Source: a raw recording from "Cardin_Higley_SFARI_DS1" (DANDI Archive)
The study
MeCP2 regulates gene expression; its loss causes Rett syndrome and its excess MECP2 duplication syndrome. The authors image the neocortex of awake, head-fixed mice to compare large-scale activity in control, MeCP2 knock-down and MeCP2 overexpression animals.

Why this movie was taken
It is one of many recordings for that comparison, not chosen for its content. Female mouse 406, CRISPR MeCP2 overexpression, no listed stimulus. Both hemispheres of dorsal neocortex are seen from above (possibly rotated or mirrored). GCaMP (470 nm excitation) brightens with pooled neural activity; the authors corrected for blood flow. Left: fluorescence, fixed contrast, gamma 0.7. Right: dF/F against each pixel's clip mean, -3.6% (black) to +7.4% (white), smoothed; changes along the midline and rear veins are likely residual blood signal, and mottling is noise. The clip runs 0 to 59.7 s, 200 frames about 0.3 s apart, each averaging three 10 Hz raw frames; every 4th image line was used. No motion or bleaching correction was added. Scale not recorded. In 2 s means, wheel speed is 0 until 54 s, then 4, 6 and 20 cm/s; face movement is 12 to 25 until 54 s, then 65, 48 and 54 (0 to 100 session scale).

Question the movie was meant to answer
How does cortical activity vary over space and time in this awake mouse, and does it relate to running or face movement?

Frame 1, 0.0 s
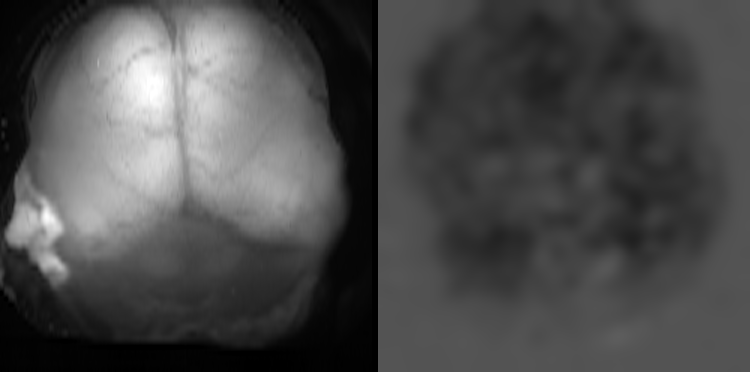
The two hemispheres of dorsal neocortex lie side by side, with motor and somatosensory areas toward the front and visual and retrosplenial areas toward the back. The superior sagittal sinus runs between them and meets the transverse sinuses at the rear, where darker tissue, probably midbrain and cerebellum, begins. When neurons fire, calcium enters through voltage-gated channels and binds GCaMP, so each patch reports the pooled activity of many cell bodies, dendrites and axons, mostly in the upper layers. The sensor lags spiking and cannot resolve single cells. The uneven resting fluorescence reflects sensor expression, optics and overlying vessels as well as activity, so the dF/F map is the better guide to change.

In awake mice, thalamic input, long-range and callosal connections, and arousal-linked acetylcholine and noradrenaline shape these patterns. MeCP2 overexpression could alter that coordination by changing gene expression and synapses, but one animal cannot show this.

The cortex now appears to be in a low-activity state: most of both hemispheres sits slightly below its clip-average dF/F, with no coherent active area. The faint mottling is mostly noise. The wheel is still and face movement is low, consistent with quiet wakefulness. The below-average level may partly reflect stronger activity later, which raises the mean.

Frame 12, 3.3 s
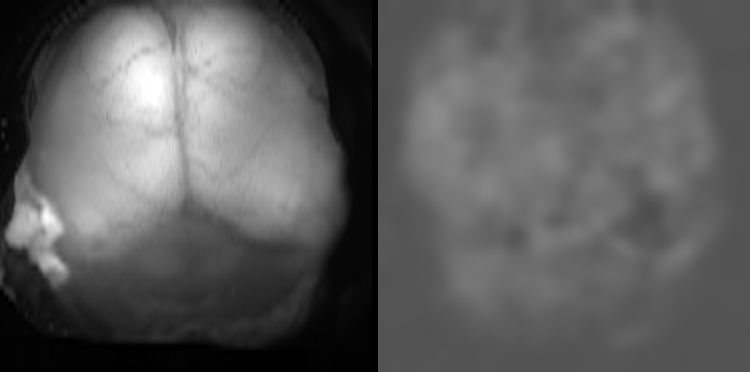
The cortex swings between low and high activity together across both hemispheres, so the opening quiet state was one phase of a fluctuation rather than a steady baseline. From 0.3 s the medial posterior cortex on both sides, probably retrosplenial, brightens, and for about half a second the rest stays low. By 1.2 s nearly the whole dorsal cortex is modestly above its mean. Medial areas fade first, leaving frontolateral patches on both sides brightest at 1.5 s, and the cortex then sinks to about 2% below its mean at 2.4 s, deepest in that same medial region. Recovery from 2.7 s again shows earliest in medial and central areas, and by 3.3 s a second broad rise has replaced the trough.

Bilateral synchrony suggests callosal coupling or shared thalamic and neuromodulatory drive pushing many neurons toward firing together, then letting them fall quiet as calcium clears. Retrosplenial cortex may lead, but two cycles cannot establish this. The wheel is still and face movement low, so running does not explain the swings. Because tissue behind the cortex also brightens, scattered light or residual blood or motion signal may contribute; the small dark spots along the rear veins are probably vascular.

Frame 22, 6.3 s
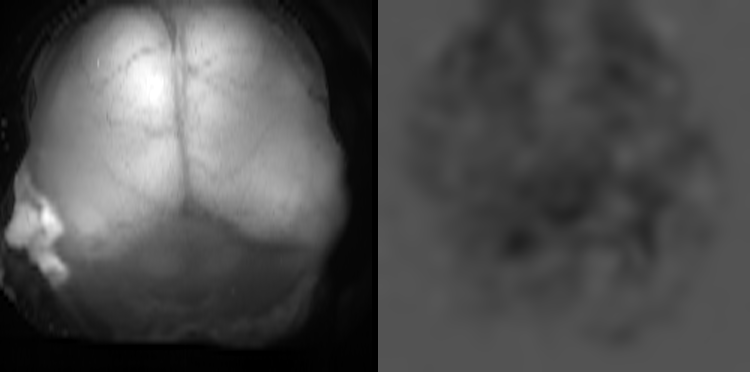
The cortex drops out of its second broad high phase and settles into a quieter state, but the areas do not fall together. By 3.9 s medial posterior cortex, probably retrosplenial, is lowest. The cortex rises briefly back above its mean at 4.2 s; a posterolateral patch in one hemisphere, probably visual, stays raised at 4.5 s, and most areas dip again by 4.8 s. At 5.4 to 5.7 s a patch along the midline rises while frontal and lateral areas stay low, and by 6.3 s it too has sunk below average. Retrosplenial neurons on the two sides may therefore be firing together partly independently of motor and sensory areas, perhaps through their own thalamic and callosal inputs. The midline sinus makes residual blood signal a serious alternative, although the patch is broader than the vessel.

Tissue behind the cortex stays bright at 3.9 s as cortex dims, and is brightest of all at 4.2 s, which weakens my earlier suggestion of scattered cortical light; midbrain activity, blood or motion could explain it. The wheel remains still, so running does not drive these changes.

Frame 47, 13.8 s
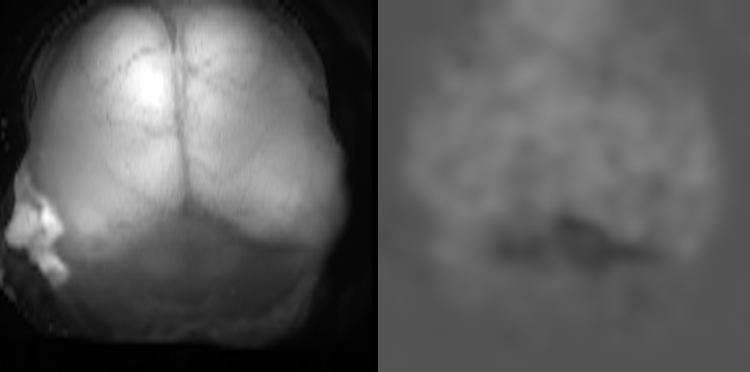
The cortex keeps cycling between low and high activity, about every two seconds, but anterolateral and medial areas take turns within the swings. A high phase at 6.9 s gives way to a trough at 7.5 to 7.8 s, lowest in medial posterior cortex, and most areas are high again by 8.4 s. Medial posterior cortex, probably retrosplenial, then drops first, reaching about 3.5% below its mean by 9.3 to 9.6 s, its lowest so far, while frontolateral rims on both sides hold out longer. At 10.2 s matching anterolateral patches, probably somatosensory, stand out on both sides as the midline stays dim. By 11.4 s this has reversed, with the midline brighter than its flanks. A high phase at 12.0 s and a deep shared trough at 13.2 s follow, and nearly the whole cortex is above average at 13.8 s.

The reversal supports two partly separate bilateral networks beneath a shared drive. Thalamic and callosal input could synchronise somatosensory neurons across hemispheres; small whisker or face movements might contribute, although face movement is low and the wheel is still. The dark band along the rear veins persists even as cortex brightens, so it is probably residual blood signal, which may also exaggerate the medial posterior dips.

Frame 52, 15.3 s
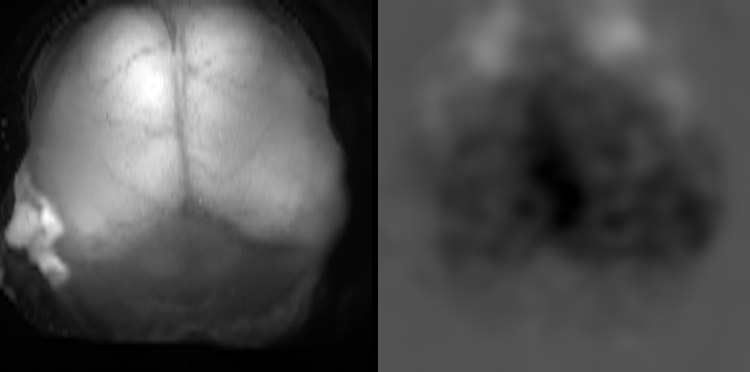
The cortex splits along its front-to-back axis: frontal areas stay active while the rest falls quiet. The shared high phase holds until about 14.1 s, then medial posterior cortex begins to fall. By 14.7 s paired frontal patches, probably secondary motor cortex, have brightened beyond their earlier level, so they are not simply slower to fade. The low phase then spreads forward and sideways through probable retrosplenial, visual and somatosensory areas, and by 15.3 s it leaves mainly the shrinking frontal patches and faint anterolateral flanks above their surroundings.

Loss of shared drive would let posterior neurons fall quiet and clear calcium over about a second, while thalamic and callosal loops could sustain the two frontal areas together. This adds a frontal pattern to the two bilateral networks I proposed. A small facial movement could contribute, but face movement averages low and the wheel is still. Blood signal may deepen the midline minimum, yet the trough extends well beyond the vessels.

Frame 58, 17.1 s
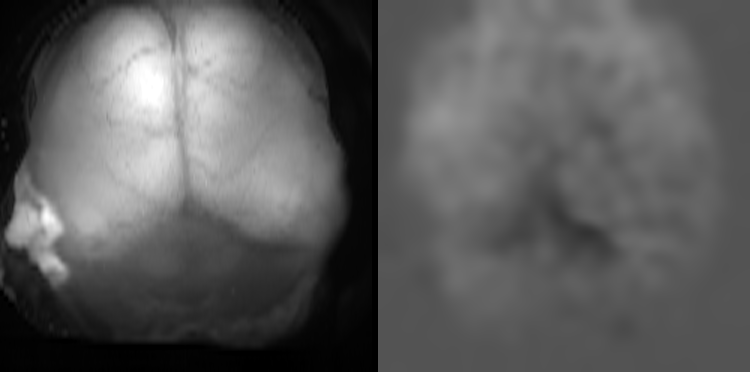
The cortex completes its fall and then rebounds from back to front, with medial posterior cortex leading. The frontal patches fade by 15.6 s, so nearly the whole dorsal cortex shares the trough by 15.9 s. Recovery begins weakly at 16.2 s. At 16.5 s probable retrosplenial cortex is already above its mean while frontal and lateral areas remain low. Most areas have joined by 16.8 s, frontal cortex last. By 17.1 s frontal and lateral areas are brighter, and medial posterior cortex is already dipping.

Retrosplenial cortex also led the rise at 0.6 s and the fall from 14.1 s, which strengthens my tentative suggestion that it leads. Its neurons may recruit frontal areas through cortical connections, or a shared thalamic or neuromodulatory drive may reach them earlier. The wheel is still, so running is not the trigger. A paired bright and dark edge along one rear vein suggests slight brain movement or vessel change, making the local dip there less certain.

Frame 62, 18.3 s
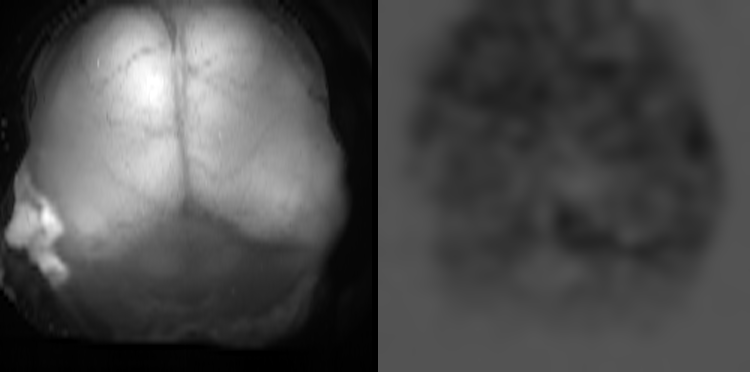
The cortex falls into another shared low phase, again with its back and front out of step. At 17.4 s the medial posterior dip spreads forward along both sides of the midline while frontal and lateral areas stay high. By 17.7 s paired frontal patches, probably secondary motor cortex, outlast their surroundings, as they did near 15 s, which makes that frontal pattern a repeatable one; posterior cortex of one hemisphere is also above its mean. Frontal and anterolateral areas then drop sharply by 18.0 s, leaving mainly a medial posterior patch, probably retrosplenial, slightly above its mean. By 18.3 s that patch has sunk too, and nearly the whole cortex is low, deepest in frontal and central areas.

This retrosplenial rise recruits no frontal response, which weakens my idea that its neurons drive frontal areas. Its own thalamic input, or a shared drive arriving at different times, fits better, and the one-sided posterior response suggests local input too. The frontal drop, within about 0.3 s, is fast for blood flow and suggests withdrawn synaptic drive, although tissue behind the cortex dims too, so slight motion could contribute. The wheel remains still.

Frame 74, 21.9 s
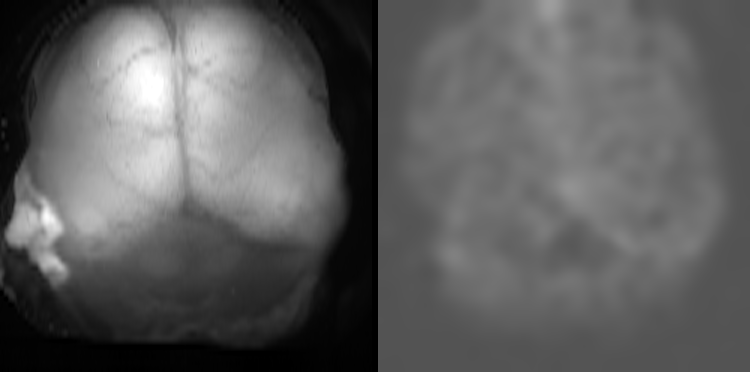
The cortex stays in a weak, unstable low state for about three seconds, then rises almost everywhere within about 0.6 s. Central and medial areas recover slightly by 18.9 s while frontal cortex stays low. Posterior cortex follows at 19.5 s, but by 20.1 s the pattern has reversed: medial posterior cortex, probably retrosplenial, is lowest and anterolateral areas on both sides are near or just above their mean. This repeats the alternation seen near 10 s, supporting two partly separate bilateral networks.

At 21.0 s a medial posterior patch stands above its mean while the other areas sink, and by 21.3 s only a midline strip remains near its mean. The patch is wider than the sinus, which favours early retrosplenial activity over blood signal alone. At 21.6 s the midline and one hemisphere's posterior areas are recovering, and by 21.9 s both hemispheres are above average, including the frontal midline. So broad and fast a rise fits shared thalamic or neuromodulatory drive better than gradual spread from one area, though retrosplenial cortex was active first. Tissue behind the cortex brightens too, so blood or motion may add to the rise. The wheel is still, so running is not the trigger.

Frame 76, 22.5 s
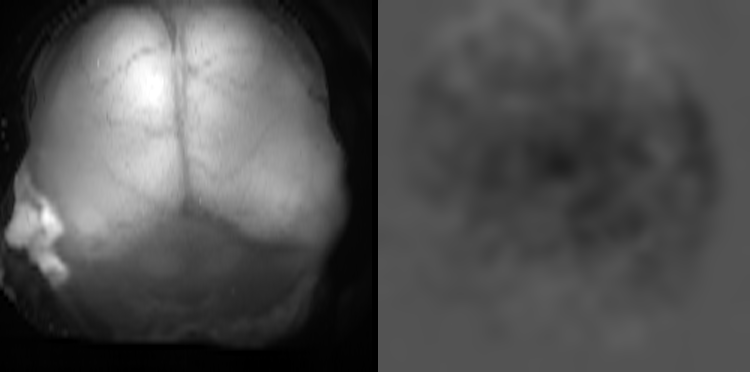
The cortex loses its shared high phase almost as quickly as it gained it, and frontal areas again fall last. By 22.2 s medial and central areas of both hemispheres have lost most of their rise, while frontal cortex stays well above its mean. By 22.5 s most of the cortex is low, deepest around the midline in probable retrosplenial cortex, and only faint frontal activity remains.

This medial-to-frontal order recurs, as near 12.3, 15 and 17.5 s, so frontal networks probably hold their activity longer when shared drive is withdrawn. This time one hemisphere's frontolateral patch is clearly stronger, so the two sides are not locked together; local recurrent or thalamic input could sustain it. Tissue behind the cortex dims only to about its mean, so a uniform brightness change cannot explain the cortical trough, though residual sinus signal may deepen its midline minimum. The wheel is still, so running did not trigger the fall.

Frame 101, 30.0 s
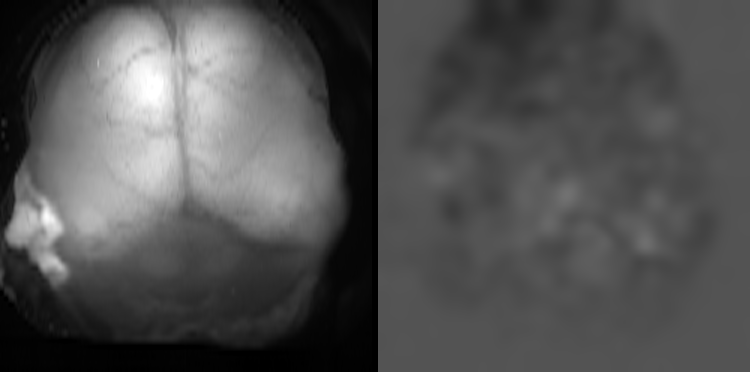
The cortex passes through a deep shared low phase, rebounds and keeps cycling, with front and back again out of step. At 23.4 s a medial posterior patch, probably retrosplenial, is near its mean while other areas are low; by 23.7 s it has mostly sunk too. The rebound at 24.3 s is strongest in that region and weakest frontally, like the back-to-front rebound near 17 s. Posterior areas then fall first, and at 25.5 to 25.8 s frontal, anterolateral and midline areas rise on both sides while lateral posterior cortex, probably visual, lags. After weaker swings and a high phase at 28.2 s, frontal and lateral areas sink into another trough by 29.7 s, with a medial posterior patch least depressed. By 30.0 s posterior cortex is near its mean while frontal cortex is lowest, more so on one side.

Retrosplenial neurons thus often recover early, perhaps through their own thalamic input, but the visual lag shows that posterior areas do not move as one block; thalamic or neuromodulatory drive probably reaches these networks in varying order. Tissue behind the cortex also dims at 23.7 s, and a bright streak along a rear vein suggests residual blood signal or motion. The wheel is still, so running explains none of this.

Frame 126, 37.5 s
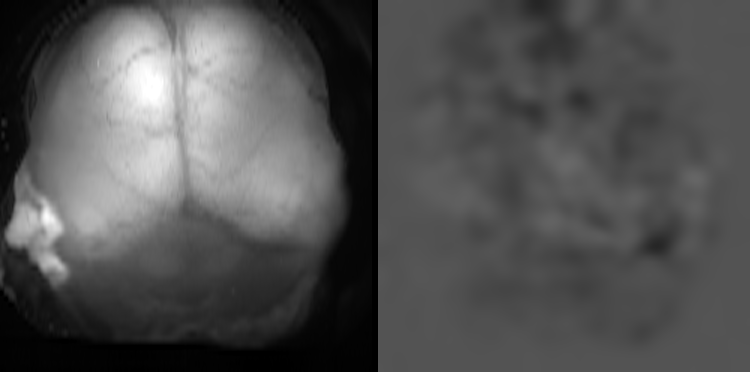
The cortex alternates along its front-to-back axis through several cycles. At 31.2 s most cortex is modestly above its mean, more strongly on one side. By 32.4 s posterior and central areas, probably retrosplenial, visual and somatosensory, are active on both sides while frontal and anterolateral areas lie low. Shared dips follow at 33.0 s and, more deeply, at 34.5 s. Recovery at 35.1 s starts in posterior and central areas, with paired dips left in probable secondary motor cortex, and by 35.4 s nearly all cortex joins one of the strongest high phases so far. At 36.0 s posterior and central areas are falling while frontal cortex stays above its mean, and by 36.3 s medial posterior cortex is lowest and the frontal edge is near its mean. Anterolateral areas lead another rise at 36.9 to 37.2 s, which fades by 37.5 s with the frontal midline low.

In the 35 s cycle frontal cortex rises late and falls late, so shared drive may reach it after posterior cortex, or it may have separately timed thalamic input. Tissue behind the cortex dims at 31.2 s while cortex is high, but brightens with it at 35.4 s and dims with it at 36.3 s, so blood or motion may add to that swing, especially along the midline sinus. The wheel is still, so running is not the cause.

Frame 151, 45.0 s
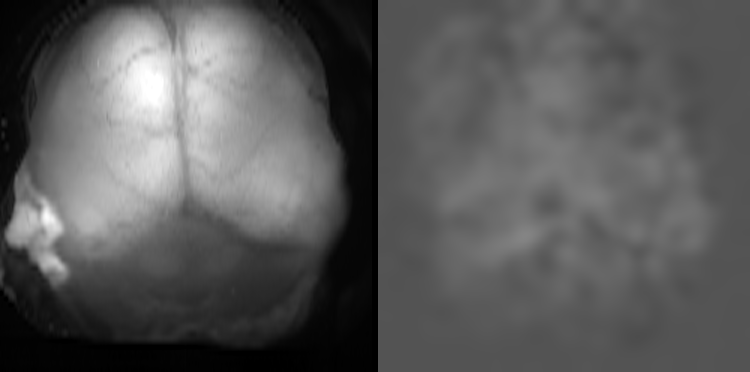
The cortex rises together, sinks in steps into one of its deepest shared troughs and rebounds, with front and back trading order on the way down. Medial posterior cortex leads the rise from 37.8 s, both hemispheres are high by 38.4 s, and frontal and lateral margins are strong at 38.7 s. By 39.3 s frontal and anterolateral cortex has dropped while paired posterior bands, probably visual, stay above their mean. The order then reverses: at 40.8 to 41.1 s posterior and central areas are low while frontal areas remain near their mean. Medial areas recover partly at 41.4 s, and by 42.6 to 42.9 s nearly all cortex is low. Because the front falls first in one step and last in the next, separately timed thalamic or neuromodulatory drive remains the better explanation.

At 43.5 to 43.8 s matching anterolateral patches, probably somatosensory, lead a broad high phase. By 44.4 s central and medial cortex is low again while visual areas stay near their mean, and at 45.0 s central and posterior areas lead a new rise. This again supports alternating bilateral networks. Tissue behind the cortex stays much nearer its mean during the trough, arguing against a uniform brightness change, though the bright rear chevron follows veins and is probably residual blood signal. The wheel is still, so running is not the trigger.

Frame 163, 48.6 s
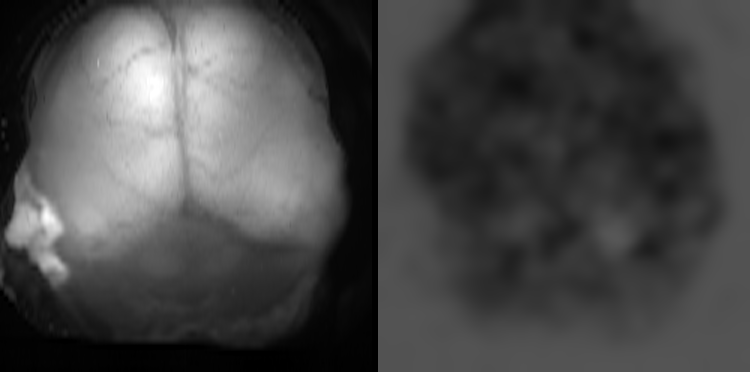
The cortex sinks into a moderate shared trough, rebounds with posterior areas strongest, then collapses into one of its deepest troughs so far. At 45.6 s medial central cortex dips first, but at 46.5 s frontal and anterolateral areas drop while medial posterior cortex stays near its mean, and by 46.8 s both hemispheres are low. The rise at 47.4 s is broad and strongest near the midline and in one posterior hemisphere. By 48.0 s posterior cortex on both sides, probably visual and retrosplenial, is clearly active, while frontal areas have already lost much of their rise. The brighter side suggests that local or thalamic input adds to whatever synchronises the hemispheres.

Frontal and central areas fall below their mean by 48.3 s, and by 48.6 s nearly all cortex is low, deepest in frontal and lateral areas, with a posterior medial patch on the stronger side least depressed. Frontal networks therefore do not always outlast posterior ones. Sudden loss of shared thalamic or neuromodulatory drive could silence neurons this broadly, but tissue behind the cortex dims too, so motion or blood may deepen the fall. The wheel is still, so running is not the cause.

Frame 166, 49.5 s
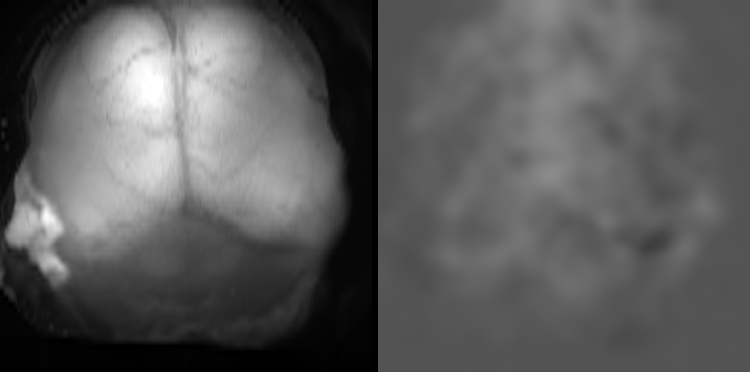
The cortex climbs out of its deep trough almost everywhere at once, mostly within about 0.3 s. Both hemispheres are still well below average at 48.9 s, reach or slightly exceed their mean by 49.2 s, and are modestly high by 49.5 s. No area clearly leads, and the posterior patch that was least depressed at 48.6 s does not seed the recovery. A return of shared thalamic or neuromodulatory drive, recruiting many neurons together, therefore fits better than spread through cortical connections, as it did at 21.9 s.

The strongest rise follows the midline from probable retrosplenial to frontal cortex, while one hemisphere's posterolateral area lags. The midline sinus could exaggerate that band, and tissue behind the cortex also brightens, so blood or slight motion may add to the rebound. A dark spot persisting near a rear vein is probably vascular. The wheel is still and face movement averages low, so running does not explain the recovery.

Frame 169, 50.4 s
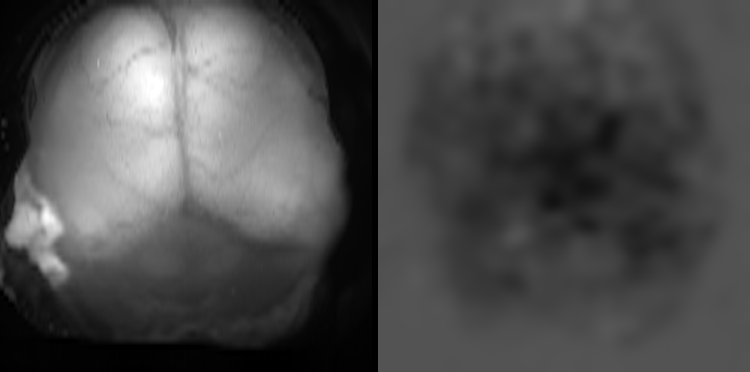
The cortex falls from its brief high phase back into a shared trough, and frontal areas again hold out longest. At 49.8 s central and posterior areas are already slipping toward their mean while paired frontal areas, probably secondary motor cortex, brighten slightly. By 50.1 s the low phase covers posterior and central cortex, leaving the frontal midline above average. By 50.4 s nearly all of both hemispheres is low, deepest in central medial cortex, with the frontal edge nearest its mean.

The small frontal rise during the fall means those neurons were not just slower to clear calcium; they probably kept receiving thalamic or recurrent input as shared drive faded. This back-to-front order is common here but not fixed, given the front-first drop at 48.3 s. The fall takes about 0.9 s, similar to the preceding rise and slower than the collapse ending at 48.6 s, so sensor decay alone does not set its pace. Tissue behind the cortex dims less than the cortex, so a uniform brightness change is unlikely, though blood signal may deepen the midline. The wheel is still.

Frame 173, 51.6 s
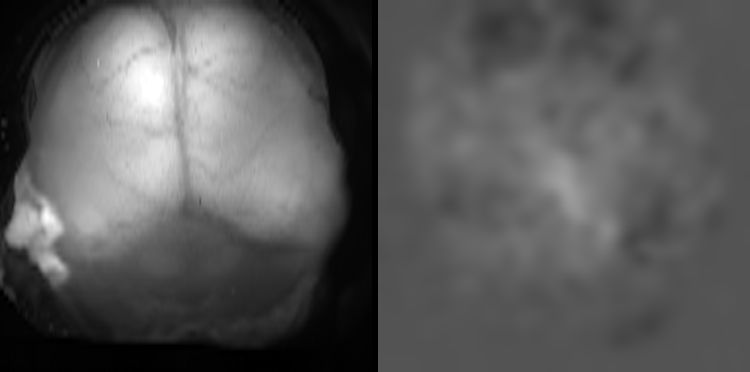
The cortex recovers from its trough with medial posterior areas leading, while frontal areas move the opposite way. By 50.7 s both hemispheres are only modestly low, and by 51.0 s a medial posterior strip, probably including retrosplenial cortex, is above its mean. Central and lateral areas join by 51.3 s. Paired frontal patches, probably secondary motor cortex, were among the least depressed areas at 50.4 s but have since sunk and remain low at 51.6 s.

Frontal neurons thus lose activity late and regain it late, as in the rebound near 17 s. A shared thalamic or neuromodulatory drive reaching them later, or separate frontal input, would fit; one sequence cannot distinguish these. The rise takes about a second, slower than the one at 49.2 s.

The brightest strip follows the midline sinus and bends along one rear vein, and tissue behind the cortex brightens by 50.7 s, before most cortex exceeds its mean. Blood or slight motion may therefore exaggerate the posterior lead, but would not readily explain the paired frontal dips. The wheel is still and face movement averages low.

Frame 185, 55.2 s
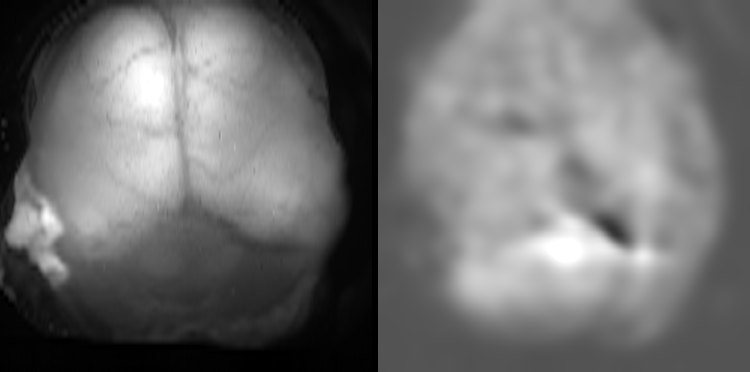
The cortex leaves its quiet cycling for the strongest, most widespread high state so far, and the rise begins at or just before movement. The frontal dips have largely gone by 52.2 s, and a modest trough follows at 53.1 s, deeper in one posterior hemisphere. Recovery has begun by 53.4 s, and at 53.7 s central and medial posterior cortex lead a surge to about 2.3% above the mean, beyond every earlier swing. At 54.3 to 54.6 s frontal and anterolateral areas, probably motor and somatosensory, lead while medial posterior cortex dips; by 55.2 s nearly all cortex is higher still.

The first step of this rise falls inside the 52 to 54 s averages, when the wheel still reads 0 and face movement 25, so sustained running did not start it; a small movement at the end of that window could have. In other mice, cholinergic and noradrenergic axons become more active before walking begins (PMC10238096), and could combine here with motor signals and whisker or limb feedback.

Tissue behind the cortex brightens early and becomes brightest of all, perhaps from midbrain or cerebellar activity. However, the paired bright and dark edges along a rear vein indicate brain displacement or vessel change, so the increase is probably not all neural.

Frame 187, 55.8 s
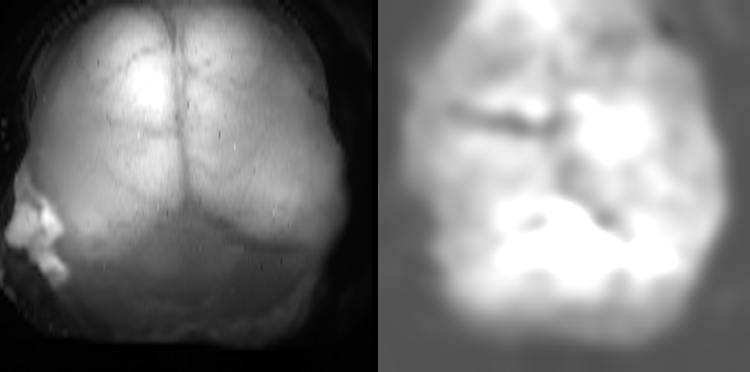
The cortex surges well beyond its quiet-period swings as the mouse moves, and now adds a strong local response to the shared rise. By 55.5 s both hemispheres are higher and a medial central patch on one side, probably limb somatosensory and adjoining motor cortex, reaches the top of the dF/F scale; by 55.8 s it has widened. Much of the frontal cortex rises less, although its midline edge brightens.

Arousal-linked acetylcholine and noradrenaline could raise excitability broadly, while limb feedback through thalamus and motor signals drive this patch. Its one-sidedness might reflect the opposite limbs stepping first, but limb movement is not shown. The other hemisphere has only a small bright spot near the matching position, partly hidden by a dark band along a crossing vein.

That band suggests vessel change or displacement. Tissue behind the cortex also saturates, so blood or motion probably inflates the global rise, though the patch is broader than a vessel edge.

